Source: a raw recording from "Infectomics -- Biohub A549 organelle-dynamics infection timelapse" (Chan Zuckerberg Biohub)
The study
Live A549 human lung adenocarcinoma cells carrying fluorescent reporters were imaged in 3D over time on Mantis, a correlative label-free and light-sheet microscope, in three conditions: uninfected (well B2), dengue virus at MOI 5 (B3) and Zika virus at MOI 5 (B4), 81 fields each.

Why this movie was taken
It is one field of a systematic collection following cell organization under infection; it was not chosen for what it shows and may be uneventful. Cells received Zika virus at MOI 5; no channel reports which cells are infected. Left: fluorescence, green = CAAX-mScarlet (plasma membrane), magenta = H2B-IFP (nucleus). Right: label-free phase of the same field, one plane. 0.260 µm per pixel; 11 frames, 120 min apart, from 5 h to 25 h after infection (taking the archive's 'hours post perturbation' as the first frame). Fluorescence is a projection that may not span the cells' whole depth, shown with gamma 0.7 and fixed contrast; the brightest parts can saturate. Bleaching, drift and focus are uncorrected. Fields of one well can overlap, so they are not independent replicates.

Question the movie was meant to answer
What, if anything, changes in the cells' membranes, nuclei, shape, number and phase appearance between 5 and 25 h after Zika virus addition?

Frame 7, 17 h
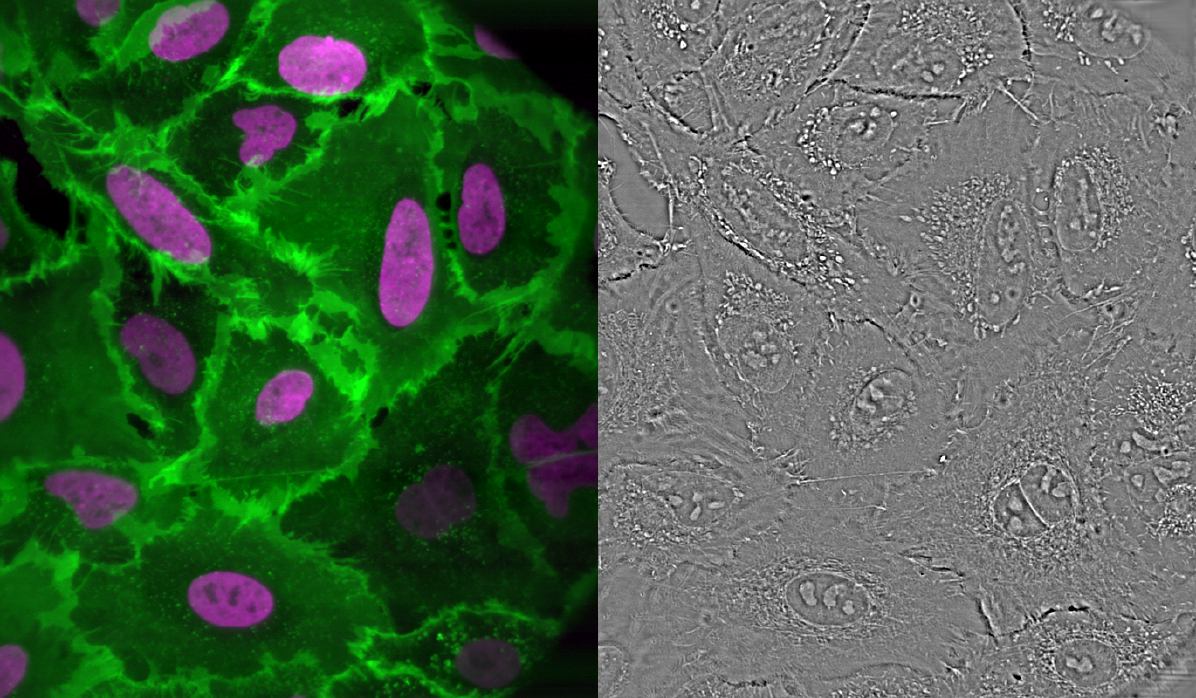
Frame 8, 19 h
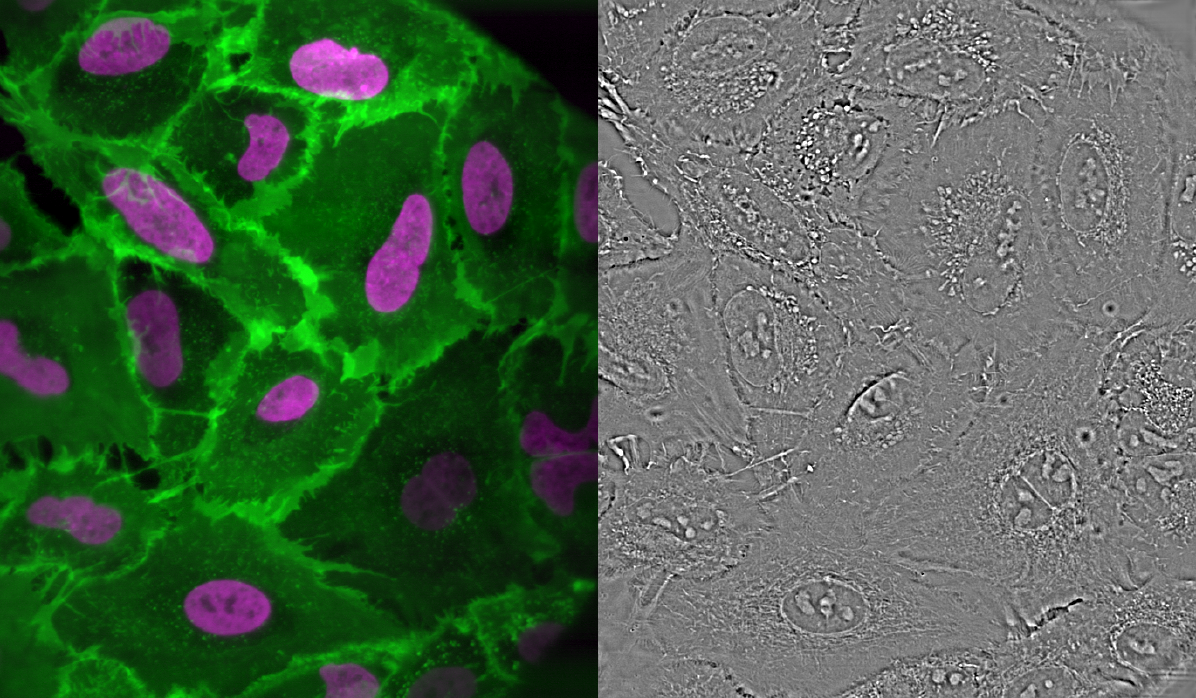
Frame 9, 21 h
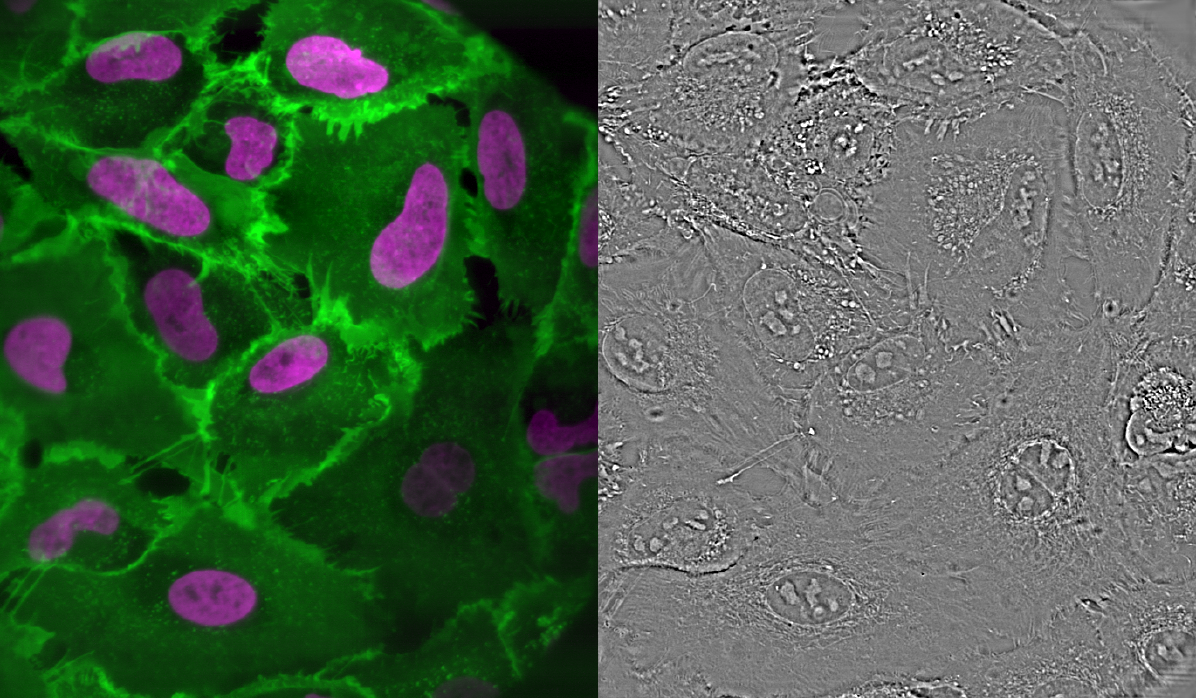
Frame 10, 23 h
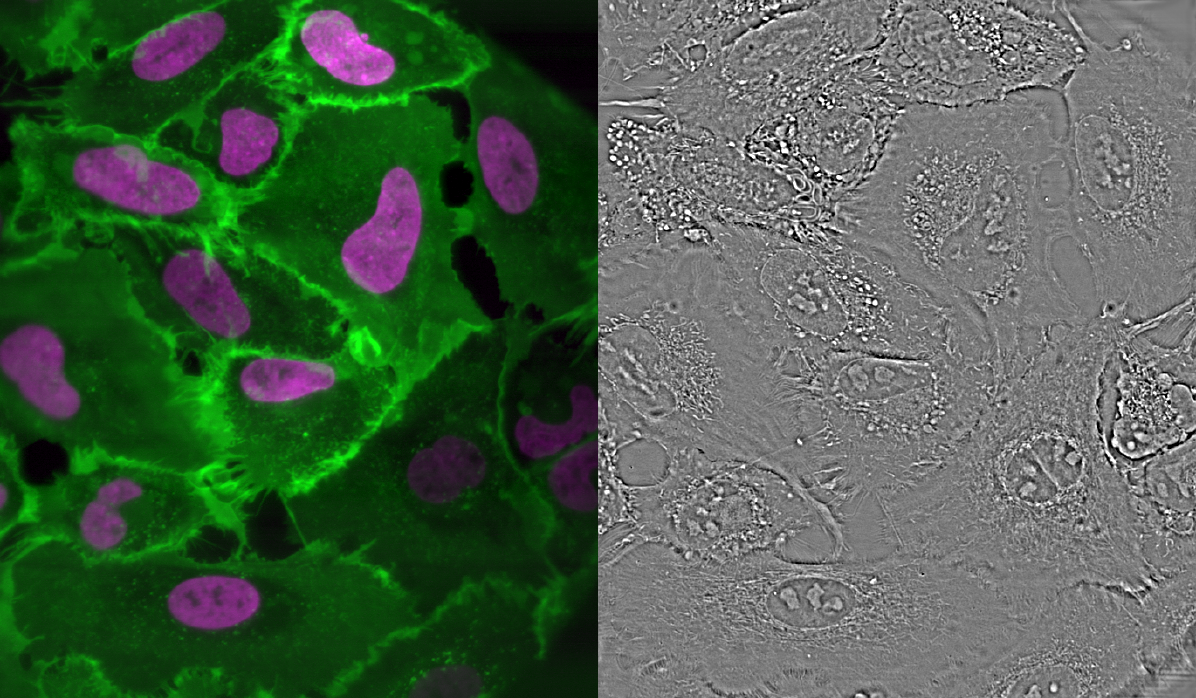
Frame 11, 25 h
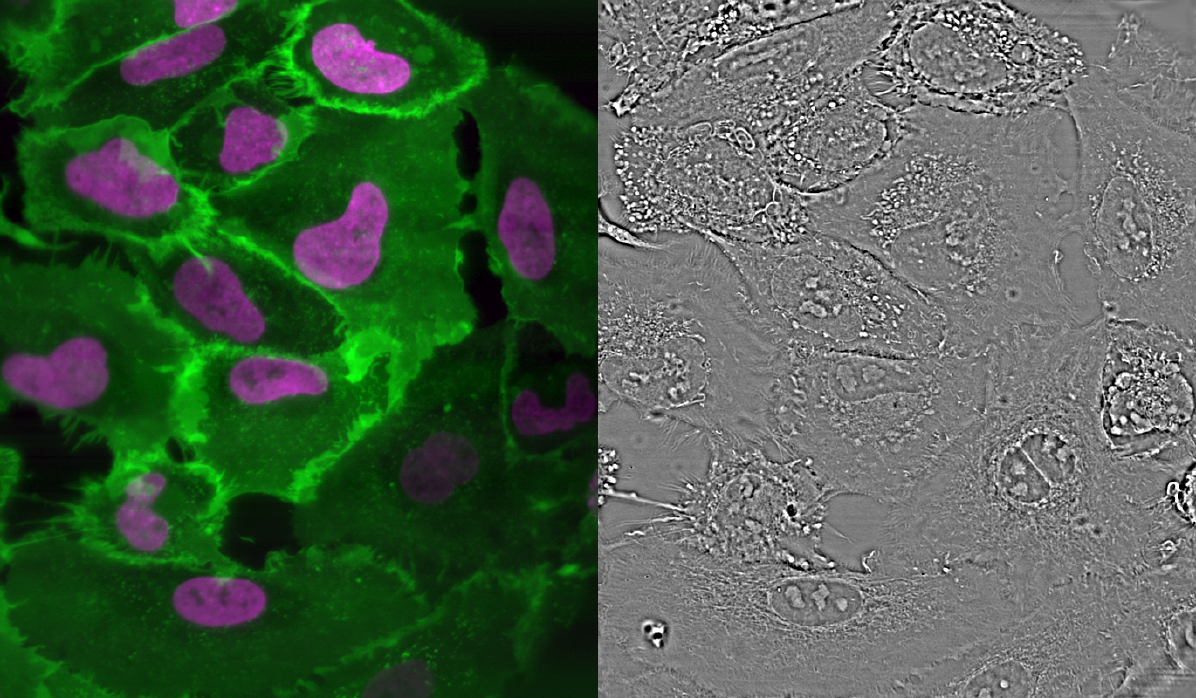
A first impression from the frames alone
Compact vacuole-like cluster beside a crescent nucleus persists for at least 4 h. Granules lay beside this nucleus at 17-19 h. By 21 h they form a dense, strongly refractile rounded cluster, and the nucleus is a crescent against it. It is still there and looks broader at 23 and 25 h, so it is not a passing shape change. Zika is known to cause cytoplasmic vacuolation in other cells, and this is the closest match in the field. A contracted, thicker stressed cell or an engulfed neighbour fragment would also look refractile.

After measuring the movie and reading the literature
Granules fill a bent nucleus before cell shrinks
In one cell of a Zika-exposed culture, a mass of fine granules sits in the hollow of a horseshoe-shaped nucleus in all six frames from 15 to 25 h, and the cell draws in from about 21 h; no large dark bubbles are seen, and whether the virus causes any of this was not tested.

The deciding tests, an ER or viral marker, z-sections and later frames, cannot be run on these movies. What follows is what one cell shows at the right edge of a Zika-exposed field, where no channel reports infection.

One slightly notched nucleus is in view at 11 h and two facing nuclei at 13 h. They are probably sisters; mitosis was not caught. By 15 h both are U-shaped with granules in their hollows.

The first reader was right that a dense granular mass sits beside a crescent nucleus at 21-25 h, 3 of 3 frames. The order was wrong: crescent and granules are there in 6 of 6 frames from 15 h, and the notch shows no trend. What changes is contrast. Phase SD in the hollow rises from 39 to 55, and fixed windows at 21-25 h exceed three uninfected ones, 58-64 against 35-44. The rise starts at 17-19 h, before the rim seen at 21 h, so contraction may not explain all of it. Whole-field texture also rises.

'Vacuole-like' is not supported. A dengue field shows a honeycomb of dark lumina; none is visible in 6 of 6 candidate frames. The candidate's grain is finer, but blob scale overlaps between dengue vacuoles and uninfected granules, so this rests mainly on sight. The image is one plane, reduced in size, and vacuoles below about half a micron would be missed. CAAX is not enriched in the mass, but the fluorescence projection may not span the cell. The phase crescent and granules cannot come from the projection, since phase is a single plane; a change of plane could alter their contrast.

The best explanation is an organelle cluster in the hollow of a bent nucleus, with contrast raised by contraction (about 55%). A549 cells with Zika are reported to round from about 24 h, but that infection acts here is inference. The main rival is a Zika ER-rich perinuclear compartment, which can be neither shown nor excluded.

One of two other Zika fields has a C-shaped nucleus with granules and a collapsed cell nearby at 25 h, untracked; its granule SD of 43-48 is close to uninfected. Nothing alike was noticed in two uninfected fields by eye at six time points. Automatic counts gave 18/342 notched nucleus-frames with Zika and 13/316 uninfected, no clear excess, with a detector that is unfit for a rate.

The record has no paper. This is a known-type event in one cell, with its time order corrected.

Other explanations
1. Zika ER-rich perinuclear replication compartment. For: perinuclear place, timing from 16 hpi and a 50-300 um2 size range; rise in texture before the rim; partial repeat in one Zika field. Against: no ER or NS3 marker; nucleus in view at 11 h already slightly notched (solidity 0.91, clipped); the paper found similar area share for compartments and matched regions of control cells, so size is not diagnostic; notched nuclei occur uninfected. About 25%.
2. ER-derived or other vacuolation. Against: no dark lumina in 6 of 6 frames while dengue vacuoles are visible in the same channel. Limit: one phase plane in a reduced image, blob scale not specific, and small vacuoles below about 0.5 um would not be resolved. About 10%.
3. Engulfed fragment. Against: granules present from 15 h, no H2B body in the hollow, no CAAX shell round the mass. About 3%.
4. Focus, plane or contrast artefact alone. For: field-wide texture also rises. Against: a rim seen on this cell and not on the binucleate neighbour, by eye. About 7%.

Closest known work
Nearest: PMC10754076 (opened at passages). Zika concentrates host ER in perinuclear main replication compartments, 50-300 um2, rising from 16 hpi, seen with ER and viral markers. Same place and time window; differs in having markers. The passages returned did not describe crescent nuclei or phase appearance. Left as new: only a possible phase-image case with a crescent nucleus, in 1 cell, unmarked.
PMC13517270 (opened at passages): Zika compartment toroidal and adjacent to the nucleus in SNB-19 and HEK293T; NS3 alone makes a similar structure.
PMC6971992 (review, opened at passages): summarises ER-derived vacuolation and paraptosis-like death, citing Monel 2017 (not opened). Differs: no large vacuoles seen here.
PMC9431523 (opened at passages): Zika-infected A549 impedance declines with rounding from about 24 hpi at MOI 1; compatible timing.
PMC6249643 (not opened, abstract only): label-free tomography of cytopathic effects, other viruses.
PMC3447744 (not opened, abstract only): kidney-shaped nucleus round the cytomegalovirus assembly compartment; same geometry, different virus.

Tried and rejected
Overlap test by template matching: uninformative, its positive control (same field, next frame) scored 0.13.
Automatic notched-nucleus counts: Zika 6/136, 7/107, 5/99; uninfected 2/174, 11/142; dengue 11/173 nucleus-frames. Pooled Zika 18/342 (5.3%) and uninfected 13/316 (4.1%), so no clear excess. The detector merges touching pairs, repeats cells over time and finds the candidate only at 25 h (1 of 6 frames), so it fails as a rate for this phenotype.
Blob scale as a vacuole test: rejected as sole evidence, because uninfected windows overlap the dengue ones.
Texture-area growth: rejected, the region reaches the frame edge and includes the rim, and the 15-h value leaked across the frame.

